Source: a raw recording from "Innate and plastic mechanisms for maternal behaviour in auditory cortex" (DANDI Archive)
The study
Mouse pups away from the nest emit ultrasonic distress calls, and virgin females can learn to retrieve them while co-housed with a mother and litter. The authors imaged excitatory or inhibitory neurons in female auditory cortex during tones, pup calls and altered calls, to ask how much call sensitivity is innate and how experience and oxytocin shape it.

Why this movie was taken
Mouse NV36 (C57BL/6), a virgin co-housed and tested for retrieval every 12 h, was imaged at baseline, first retrieval, +24 h and +48 h. This is +48 h, in a region labelled new R3. Pitch-shifted versions of a pup call were played; the session label suggests prototypical call 71b shifted by 3, 6 and 9 semitones (our reading). Sound times are not stored. In vivo two-photon imaging of a calcium indicator (type not recorded) in excitatory neurons; brighter means more calcium, which rises with firing. One grey panel, 232 frames, 0.256 s apart, 0 to 59.14 s, excerpted from raw frames 549-782 of 980. Running mean of 3 frames (0.8 s), light smoothing, fixed contrast; no correction for motion or bleaching. Scale not recorded; the picture may be rotated or mirrored.

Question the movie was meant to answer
Do excitatory cells change brightness while pitch-shifted calls are played, and if so which cells and when?

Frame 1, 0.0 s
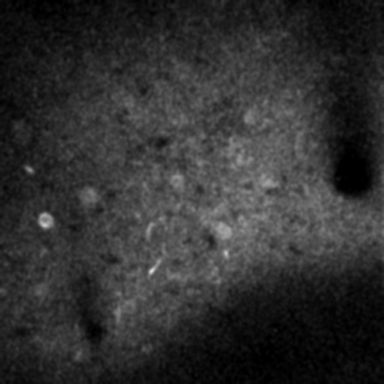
Excitatory neurons of the auditory cortex sit here in a dense felt of dendrites and axons, the neuropil, whose summed indicator signal gives the diffuse glow between cells. When a sound drives a neuron to spike, voltage-gated channels admit calcium, the indicator brightens within a fraction of a second, and it fades over roughly one to a few seconds, depending on the indicator, as calcium is pumped out. Cortical excitatory cells typically fire sparsely, held in check by local inhibition, so only a few should respond to any one call. The experiment asks whether cells in a female imaged two days after she first retrieved pups respond to a call when its pitch is shifted, that is, how broadly they are tuned.

At this moment the population looks mostly quiet: a handful of somata stand just above the neuropil. The brightest, a small ring at the far edge, holds indicator in its cytoplasm around a dimmer nucleus; one frame cannot tell firing from high expression. A few rounder cells look more evenly filled, and short bright streaks are probably dendrite or axon segments crossing the focal plane. The deep, unlabelled shadows are probably surface blood vessels absorbing light, so cells beneath them cannot be judged.

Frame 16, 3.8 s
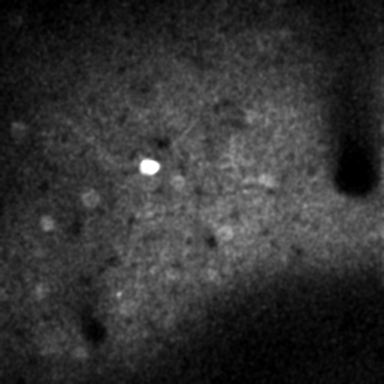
Excitatory cells fire one after another rather than together. The small ring cell at the far edge was caught early in a calcium rise: it brightens further by 0.5 s, then fades over about three seconds, so its earlier brightness was at least partly activity. That rather slow fade could reflect continued spiking or a slow indicator. As it fades, another soma near the same edge peaks modestly around 2.6 s and declines.

The strongest event is a neuron that was invisible at rest, appears as a faint ring at 3.1 s, and exceeds the display range by 3.8 s. This suggests a burst of spikes opening many calcium channels, though its true peak is hidden. Immediate neighbours stay steady and the neuropil barely changes, fitting sparse firing. Without sound times, these could be call responses or spontaneous bursts. The streaks also fade, either from falling calcium or slight tissue movement out of focus.

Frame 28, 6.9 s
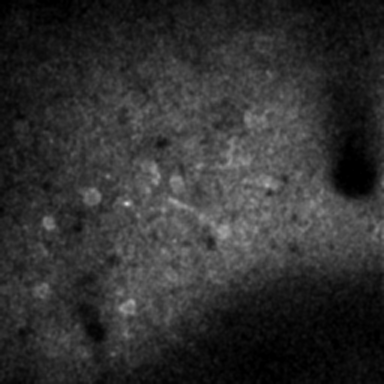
The bursting neuron is now clearing its calcium. It stays largely beyond the display range through 4.4 s, then dims steadily, still about a quarter of its displayed peak above the neuropil at 6.4 s and a faint ring by 6.9 s. With no second rise, this fits a single burst that has ended, with pumps and exchangers removing the calcium; the roughly two-second fade also includes the indicator's own unbinding.

As it fades, a neighbouring neuron becomes active. Its soma was faintly visible throughout, but one side brightens at 4.9 s, peaks near 5.4 s and is back to a plain ring by 6.4 s. That lopsided signal could be calcium entering near the base of a dendrite, or another active process overlapping the cell.

From 6.4 s a straight process, probably a dendrite, appears leading toward a soma, together with a bright spot some distance along and a ring-shaped cell near the lower vessel shadow. The process and spot rise and fade in step while the surrounding neuropil texture holds, so a brief calcium rise in branches of one cell lying mostly out of plane is more likely than a focus shift.

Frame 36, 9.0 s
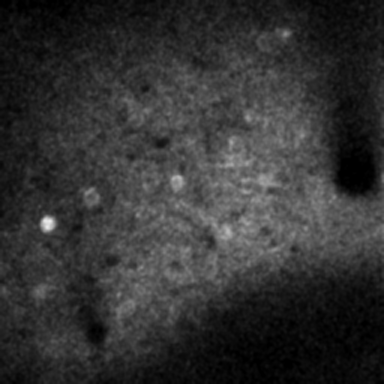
One excitatory neuron is now building up calcium while most of its neighbours stay near rest. This small round soma is the far-edge cell that was already active when the recording began, so it is entering a second burst. Only modestly bright until 7.7 s, it climbs steadily through 9.0 s and has not yet peaked. The climb outlasts the frame averaging, so repeated spikes are probably adding calcium faster than the cell can clear it. Its centre is as bright as its rim, perhaps because the focal plane grazes the soma or because indicator has entered the nucleus. The nearby larger ring cell does not brighten, so the rise is not shared by its closest neighbour. A central soma brightens slightly at 9.0 s, from a small calcium rise or a better focus. Again there is no known sound time.

The straight process and bright spot fade together by 7.7 s, as expected of two stretches of one active cell clearing calcium; thin processes clear it quickly. A fine process and bright point that appear near the opposite edge at 7.7 s, then dim as a faint soma emerges beside them, may instead reflect movement through the focal plane.

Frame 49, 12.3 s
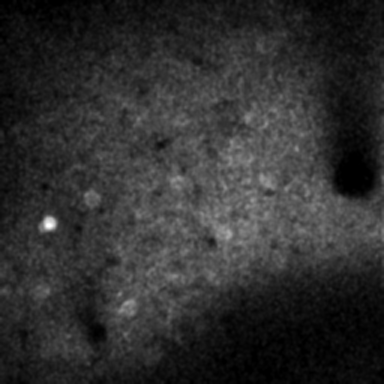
The small round neuron has gone through a sustained burst and is starting to recover. Its calcium passes the display range by 9.5 s, stays there through about 11.3 s, and falls by 12.3 s, with one edge dimming ahead of the still-bright centre. So long a plateau probably reflects repeated spikes balancing calcium removal, though a saturated indicator or clipped display would also hide a peak. The nearby ring cell shows no comparable rise; its change from ring to disc suggests the focus still wanders.

In the central neuropil, several bright spots and a short tapering process light up at 9.5 s, strengthen by 10.0 s and are gone by 10.8 s, with no bright soma attached. They are probably pieces of dendrite or axon carrying a brief calcium rise, perhaps from one cell out of plane. A focus shift could contribute, since a central soma dims at about the same time.

A soma that was indistinguishable from the neuropil, lying between the larger ring cell and the lower vessel shadow, also rises faintly from 10.0 s, peaks near 10.5 s and is almost gone by 11.3 s, a small calcium event of its own. The ring cell by the lower vessel shadow brightens again after 11.3 s, too ambiguously to call firing.

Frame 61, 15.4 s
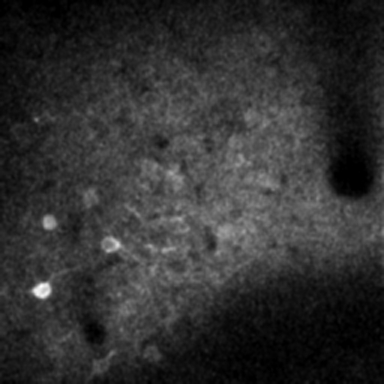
Excitatory neurons now become active in small groups, so my 3.8 s description of cells firing one after another was too general. Two adjacent central neurons brighten together at 13.8 s, peak at 14.3 s and are fading by 15.4 s. One of them is the neuron that burst so strongly at 3.8 s, now giving a second, smaller burst about ten seconds after the first. Its partner lies against the central soma noted earlier, which stays fairly steady. Shared synaptic input or a common sound could explain the pairing, and a repeated sound could explain the return.

As they fade, a faint neuron near the far edge brightens sharply at 14.8 s and reaches the display limit by 15.4 s, with a thin process, probably a dendrite, now visible leaving its soma. The soma that rose faintly near 10.5 s, undetectable at 14.8 s, appears as a bright ring with its own process, while short neurite segments light up in the central neuropil. The rises probably reflect spiking spreading calcium into dendrites, though a slight focus shift may help reveal the processes. These cells start a second or more after the central pair, so one shared trigger for all four is not established.

The small round neuron keeps clearing calcium until about 14.3 s, then levels off above the neuropil.

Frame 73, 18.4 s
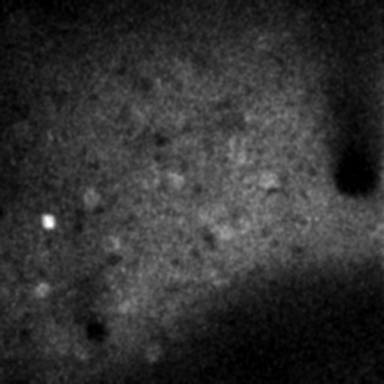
The small round neuron fires its third sustained burst of the recording while the two cells that had just become active recover. From its plateau it climbs by 16.4 s, passes the display limit by 16.9 s and is still bright at 18.4 s, so renewed spiking is probably adding calcium faster than the cell removes it. At 16.9 s one side far outshines the other, which could mean a second overlapping cell or process, or tissue movement within the averaged frames.

The ring neuron and its process strengthen until 15.9 s, then dim abruptly by 16.4 s as the central neurites vanish. The ring partly returns by 16.9 to 17.4 s before fading, so a brief focus shift probably exaggerated that drop, and some of the neurites' earlier appearance too; a second, smaller volley of spikes is also possible. The far-edge neuron loses about half its rise by 16.4 s and most of it by 17.2 s, then declines slowly, consistent with calcium clearance plus the same shift. Activity thus passes from a group back to one cell, and the repeat burst could be a call response or spontaneous.

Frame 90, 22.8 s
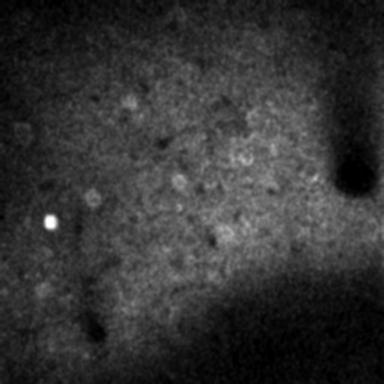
The small round neuron starts a fourth burst before clearing the calcium from its third. It dims after 18.4 s but is still well above the neuropil at 20.0 s, then climbs by 20.5 s, passes the display limit by 21.2 s and stays there through 22.8 s. Renewed spiking is probably adding calcium to what remains, so this burst need not be stronger than the others. The nearby ring cell stays close to its usual level, so the drive or excitability is again specific to one cell. Its last three bursts begin roughly 7 s and then 4 s apart, an uneven spacing that fits an excitable or intrinsically bursting cell better than a strictly repeated sound, unless some sounds fail to drive it.

By 22.8 s a soma beyond the ring cell, small rings in the central neuropil and a spot beside the upper vessel shadow become clearer together. They may be the start of another group event, but the neuropil texture changes strongly around 22 s and the central soma also sharpens into a ring, so a focus shift is the likelier explanation.

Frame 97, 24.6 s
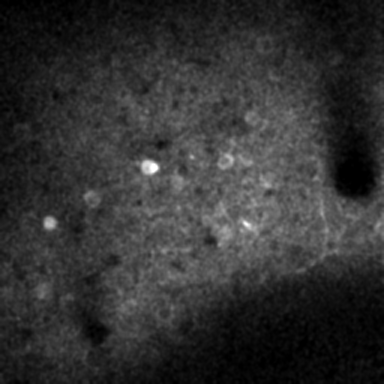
The neuron that burst at 3.8 s and again at 13.8 s is now loading with calcium a third time, as the small round neuron clears its own burst. It appears as a faint ring at 23.6 s, is very bright by 24.1 s, and keeps filling through 24.6 s, when one side exceeds the display range. So fast a rise probably reflects a burst of spikes, while the brighter side could be the base of a dendrite or an overlapping cell. Its bursts have come about ten seconds apart, and it was silent between them, which suggests a regularly repeated sound, though a slow internal rhythm is not excluded. The small round neuron dims from about 23.6 s, consistent with spiking slowing and calcium removal taking over.

A short neurite in the central neuropil and a small sliver against a central soma light up together at 23.6 s; the neurite peaks near 24.1 s and is dimming by 24.6 s, fitting a brief calcium rise in branches of one cell. The rings that sharpened at 22.8 s peak by 23.3 s, then give way to a neighbouring ring, while a long branching process emerges beside the vessel shadows. Other somata fade as new dark gaps appear, so tissue movement probably explains much of this, and weakens the group-event reading.

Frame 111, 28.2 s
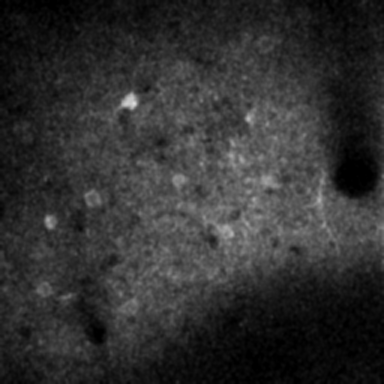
Firing passes to other neurons while the small round neuron rests. The cell that burst for the third time at 24.1 to 24.6 s dims by 25.1 s and is below half its peak by 25.9 s, consistent with a brief burst followed by calcium clearance. The branching process beside the vessel vanishes over the same interval, probably because the focus shifted.

A small elongated body near the lower vessel shadow brightens from 25.9 s, peaks near 26.4 s and fades to a short streak. It could be a grazed soma or a thick dendrite. The straight central process and its companion spot, last lit together near 6.7 s, light up together again at 26.4 to 26.9 s and are gone by 27.6 s. Their joint return supports branches of one cell whose soma lies out of plane. By 28.2 s the soma beyond the ring cell that had sharpened at 22.8 s, undetectable at 27.6 s, is bright with a tapering extension, probably a proximal dendrite, suggesting a burst. A vessel-side process reappears in a different shape then, so the plane may have moved again.

The small round neuron declines slowly without a fifth burst, which weakens any regular four-second rhythm.

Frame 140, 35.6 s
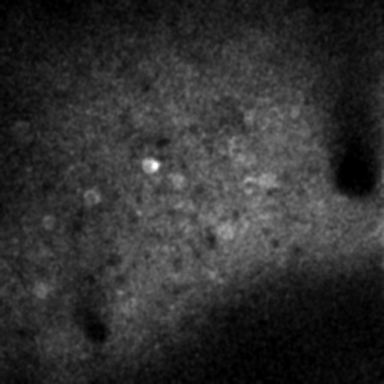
The excitatory population passes through a lull, then activity restarts. The cell that was bright at 28.2 s falls to a faint soma by 29.4 s, rises slightly again near 30.2 s and has merged with the neuropil by 33.0 s, fitting a brief burst followed by calcium clearance. The small round neuron also drops to a weak ring with no sign of a fifth burst, arguing further against a regular rhythm in that cell. Through 31.7 s no soma stands out strongly.

At 33.0 s a previously indistinct neuron beside a central soma appears as a ring around a dark nucleus. It is nearly lost at 34.3 s but partly visible at 35.6 s, so a focus shift may have exaggerated its fall. By 34.3 s the neuron that burst at about 4, 14 and 24 s, undetectable at 33.0 s, is intensely bright again while the adjacent soma stays steady. It remains bright at 35.6 s, though part has dimmed, suggesting sustained spiking or slow clearance. Each of its four bursts has begun about ten seconds after the last, with silence between, so it is probably following a repeated sound; the lull would then fall mostly within the gap between sounds.

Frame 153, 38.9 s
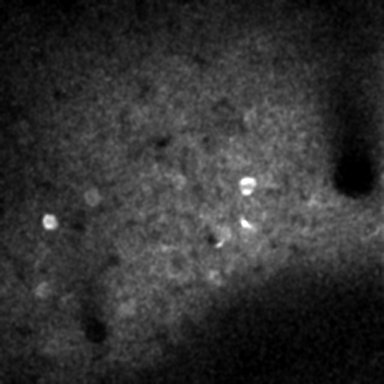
Several excitatory neurons now load calcium together, the clearest group event since 14 to 15 s. The small round neuron, only a weak disc at 38.4 s, jumps to intense brightness by 38.9 s, a fifth burst after a long rest. In the same half second, the ring neuron that appeared beside a central soma at 33.0 s surges. It had risen moderately from 37.4 s and dipped at 38.1 to 38.4 s, so this may be a second, larger burst, its bright cytoplasm still divided by a dimmer nucleus.

A short process below it lights up at 38.4 s and strengthens by 38.9 s, when a curved sliver brightens against another soma. The same two pieces lit up together at 23.6 s, when the ring neuron was silent, so they are probably branches of a different cell. The larger ring cell turns disc-like, so focus shifted slightly, but its modest change makes focus alone an unlikely cause. Shared sound drive or a spontaneous network event could synchronise these cells. The neuron with the ten-second cycle does not join, so this event falls outside its rhythm.

That neuron, bright at 34.3 s, had nearly cleared its calcium by about 37.9 s, while a cell beside the large vessel shadow peaked at 36.6 to 37.4 s and faded.

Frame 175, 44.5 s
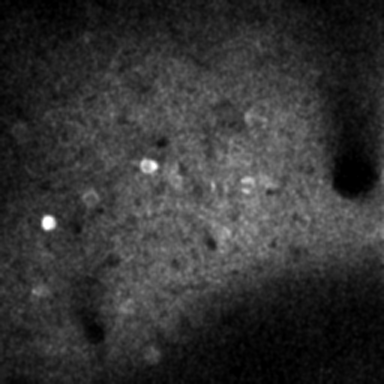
The two neurons that fired together at 38.9 s now fire again, but out of step. The divided ring cell clears to its lowest level near 41.2 s, then climbs to a second peak at 42.5 s, while the small round neuron is still falling to its own minimum. The small round neuron then begins a sixth burst by 43.3 s, exceeds the display range by 43.8 s and is near its peak through 44.5 s, while the ring cell clears its calcium. Their rises are about 3.3 s apart in the ring cell and 4.7 s apart in the small round neuron, so each has probably received its own effective drive, which weakens the idea of a tightly shared event.

The short process below the ring cell fades from 39.9 s and does not brighten with the second surge, further evidence that it belongs to another neuron. The ring cell by the lower vessel shadow brightens moderately near 40.2 s.

By 44.5 s the neuron with the ten-second cycle, undetectable at 43.5 s, is intensely bright for the fifth time, with most immediate neighbours near rest. Its onsets at about 3, 14, 24, 34 and 44 s are too regular for most spontaneous firing and fit a repeated sound, while the other two cells follow no such schedule.

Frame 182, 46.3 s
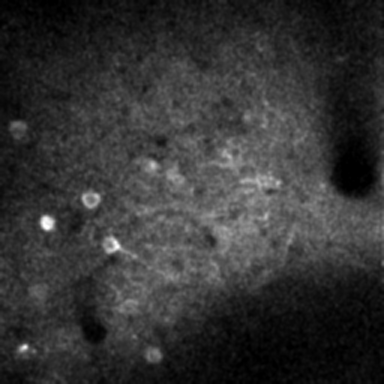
Excitatory neurons now switch from isolated firing to a group event. The neuron newly bright at 44.5 s holds near its peak to 45.1 s, then clears more than half of its calcium by 46.3 s, fitting one brief burst. Its small partner against the central soma, which fired beside it at 14.3 s, peaks again at 45.3 to 45.6 s, so this pair joins on some cycles but not on all. The small round neuron also dims to about 45.6 s, but brightens again by 46.3 s, probably from renewed spiking on top of leftover calcium.

By 46.3 s its larger ring neighbour, which stayed near rest during earlier bursts, brightens sharply. The process-bearing neuron last active at 15 to 17 s, barely visible at 46.1 s, becomes a bright ring with its process, probably a dendrite. A far-edge soma, one near the lower vessel shadow and a small cell in the corner beyond it also rise, while neurites light up in the central neuropil. The divided ring cell gives way to streaks there, so a focus shift contributes, but it would not easily explain such strong rises in separated somata.

Some of the same cells took part near 15 s, so a shared sound or spontaneous network activity may be recruiting an overlapping group.

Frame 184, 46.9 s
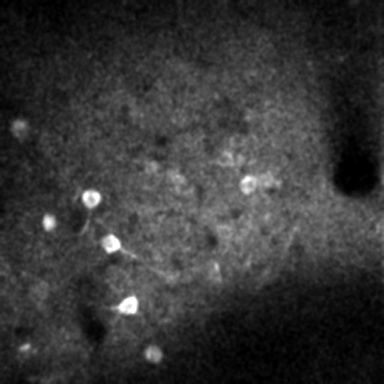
The excitatory group event is spreading, with at least five neurons now loading calcium together. The larger ring neuron and the neuron with a process rise first and keep climbing through 46.9 s, almost filling in over their dimmer nuclei. The ring cell by the lower vessel shadow, faint at 46.3 s and never more than modestly bright before, becomes a clear ring by 46.6 s and exceeds the display range by 46.9 s, so it probably started a burst slightly later. A soma just beyond it brightens too. Frame averaging prevents exact ordering.

Thin processes, probably dendrites, now show beside the three brightest cells, one continuing faintly for several soma widths. Spikes spreading back into dendrites could raise calcium there, with the fainter stretch leaving the plane or carrying less calcium.

A ring returns where streaks crossed the centre at 46.3 s, then brightens. It is probably the divided ring cell, so returning focus may add to renewed firing. The small round neuron instead dims slightly, so the drive is not uniform. Bulk neuropil rises only a few per cent, favouring a selected subset over general excitation, whether driven by sound or spontaneous.

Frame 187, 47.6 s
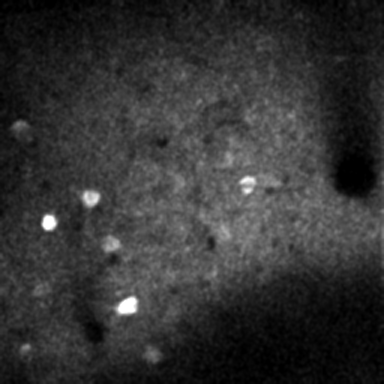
The excitatory group event is breaking up, with each neuron following its own course. The neuron with the long process falls fastest, dimming from 47.1 s to a modest disc at about half its peak by 47.6 s, while the larger ring neuron declines only slightly. The cell that joined last fills in completely by 47.1 s and stays beyond the display range, probably because it began later, fired longer or has saturated its indicator.

The small round neuron moves the opposite way. It brightens by 47.4 s and exceeds the display range by 47.6 s, so it probably received fresh drive as the others wound down, though its rounder outline allows some help from focus.

The long process and the central neurites largely vanish by 47.1 s, before most somata have dimmed much, and the neuropil texture is changing strongly, so a focus shift is likely and probably exaggerates the fastest soma's fall. The divided ring cell stays bright, and a narrow dark band crosses it at 47.6 s. The same band marked this cell at 38.9 and 42.8 s, so it is probably its dimmer nucleus.

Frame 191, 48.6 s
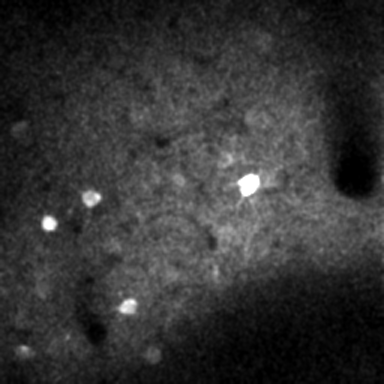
The divided ring neuron fires its strongest visible burst yet while the rest of the excitatory group recovers. Its soma dims at 47.9 s, partly returns by 48.1 s and surges past the display range by 48.4 s, hiding its nucleus. The momentary dimming coincides with the largest change in neuropil texture so far, so tissue movement explains it better than a real fall in calcium; the surge that follows persists, so it is probably firing. Several fine processes now radiate from the soma, and a thinner one continues below it. They are probably its dendrites, filled with calcium as spikes spread back into them, although sharper neuropil texture suggests that a focus shift also helps reveal them.

The neuron that joined the group last drops back into display range, and the one with the long process nearly merges with the neuropil, fitting calcium clearance. The small round neuron stays bright and the larger ring neuron dims only slightly. Such cell-specific timing suggests separate drive or excitability, whether sound-evoked or spontaneous.

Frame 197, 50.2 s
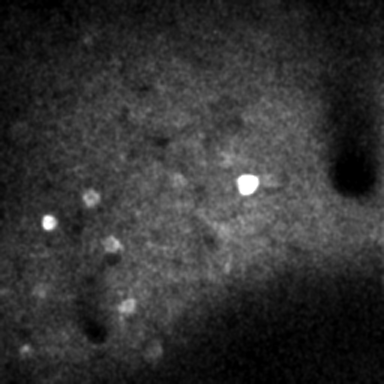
The excitatory group is mostly recovering, but the divided ring neuron holds its calcium high. Its soma stays beyond the display range through 50.2 s, probably from continued spiking, although a saturated indicator or slow clearance would look the same. Its radiating processes have largely faded by 49.7 s. Thin dendrites can clear calcium faster than a soma because they have more membrane for their volume, but the soma also becomes rounder, so a focus shift is at least as likely.

The larger ring neuron fades steadily until its dimmer nucleus shows again, and the late joiner dims too, fitting calcium removal after their bursts. The small round neuron loses only a little brightness. Between the ring neuron and the late joiner, the process-bearing neuron, lowest at about 48.6 s, re-emerges gradually from 49.2 s and is clearest at 50.2 s. Its second rise so soon after the group event suggests renewed firing, though a dark gap beside it deepens in parallel, so movement into focus may contribute. A short central neurite brightens to about 49.4 s, then fades, with no active soma attached.

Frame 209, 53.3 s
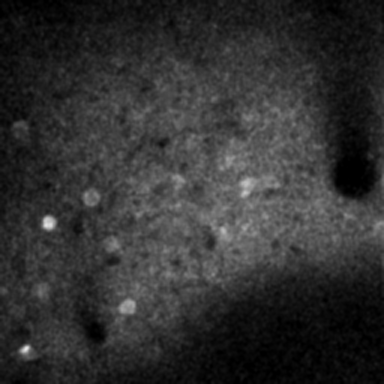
The divided ring neuron ends its sustained burst as the process-bearing neuron fires again. That soma, already re-emerging at 50.2 s, surges by 50.7 s, about four seconds after its peak in the group event, stays bright through about 51.7 s, then falls to under a third of its peak by 53.3 s. Its long, straight process, the one that lit up at 46.9 s and probably a dendrite, reappears at 50.7 s but is gone by 51.2 s while the soma stays bright, fitting faster dendritic clearance or loss of focus.

The straight central process and its companion spot light up at the same time, their third joint appearance after 6.7 and 26.9 s, and shrink to one spot by 51.7 s, so an out-of-plane cell may share the same drive. A small soma beside the larger ring neuron also flares briefly near 51.5 s.

The divided ring neuron shows its dimmer nucleus again at 52.2 s and is only a weak patch by 53.3 s, as calcium removal overtakes entry. The small round neuron begins to dim slowly after about 51.7 s, while the small corner cell beyond the late joiner, active since the group event, reaches its brightest near 52 s, keeping activity sparse and staggered.

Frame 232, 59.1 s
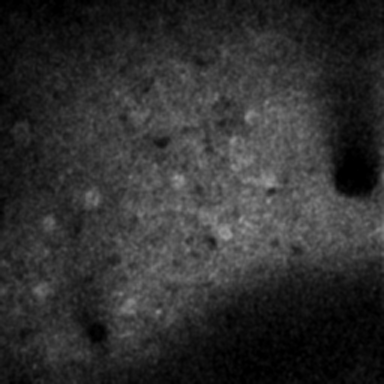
The excitatory population ends the recording in another lull, after one last brief burst. The neuron with the ten-second cycle, indistinct at 53.3 s, appears as a ring by 54.3 s, is near its peak from 54.5 to 55.6 s and has largely faded by 57.1 s. It is its sixth burst, smaller than most, and again about ten seconds after the previous one. Its adjacent soma stays nearly level, so this is probably a cell-specific calcium rise. The divided cell briefly sharpens into two bright halves at 54.3 s before fading, from a small extra rise or a focus shift.

The corner cell, the late joiner and the small round neuron lose calcium over several seconds, as removal outpaces entry. The small round neuron's slight rebound at 58.1 s coincides with sharper neighbours and a transient bright point by the late joiner, so focus movement is more likely than another burst.

Overall, most active neurons fired irregularly, but one fired on every turn of a ten-second cycle and is the best candidate for a sound-driven cell. Without sound times, neither the driving sound nor any preference for a pitch shift can be named.

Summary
Auditory cortical excitatory neurons turn spikes into brief calcium rises, which the indicator reports and pumps and exchangers then clear. Here a few somata flared above a nearly level neuropil, mostly in sparse, staggered bursts of one to several seconds. One neuron, invisible at rest, burst six times, beginning at about 3, 14, 24, 34, 44 and 54 s, or every 10.2 s, and was silent between. The small round neuron at the far edge was active about seven times, without regular spacing: at the start and from 8.8, 16.0, 20.4, 38.7, 43.4 and 46 to 47.4 s. Small groups rose at 14 to 15 s, at 38.9 s and, most clearly, at 46 to 47 s, when at least five neurons loaded calcium and some showed processes, probably dendrites. The divided ring neuron then held a long burst from 48.4 to about 52 s, and the process-bearing neuron fired again at 50.7 s. Lulls came at about 30 to 32 s and after 57 s. Focus shifts, strongest near 22 and 48 s, altered some outlines and fine processes.

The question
The movie answers this partly. Excitatory cells clearly changed brightness: the ten-second neuron and the small round neuron at the times above, the divided ring neuron at 38.9, 42.5 and 48.4 s, the process-bearing neuron at 10.5, 15.9, 46.9 and 50.7 s, and the larger ring neuron and late joiner at 46.9 s. Several central somata stayed nearly steady. The ten-second neuron is probably sound-driven. A cell in another mouse hearing pitch-shifted calls also brightened on all six turns of a cycle of the same length, at nearly the same point counted from the start of its recording, which points to a shared playback schedule. Across all detected cells, neither field showed significant locking, so most activity here cannot be tied to sound. Which pitch shift drove which burst is unknown, so tuning cannot be judged. Vessel shadows also hide some cells.

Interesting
1. The ten-second neuron responded on every cycle, but its second and sixth bursts were about half the height of the others, several of which were clipped. If sounds differed in pitch shift, this could be graded tuning; it could equally be adaptation, brain state or focus. A small partner beside it fired only with the bursts at 14 and 45 s, and might be more selective. I am fairly confident of the timing, not of the cause. In trained mice, about 5% of layer 2/3 auditory cortical cells burst reliably to a learned sound (PMC7459331), so a rare reliable cell is plausible. Test by aligning the bursts to the sound log and adding silent trials.

2. The small round neuron fires often but off this cycle. It could be intrinsically excitable, driven by movement or arousal, or unhealthy from overexpressing indicator. The repetition is certain, the cause unknown. Test by recording in silence with behavioural video and checking for nuclear indicator.

3. The two strongest group events share only some members. The process-bearing neuron and a soma near the lower vessel shadow appear in both, but the far-edge neuron shines only near 15.4 s, while the larger ring and late joiner shine at 46.9 s. Overlapping ensembles might reflect different sounds or spontaneous state; confidence is low. Test with sound-aligned repeats and shuffled event times.

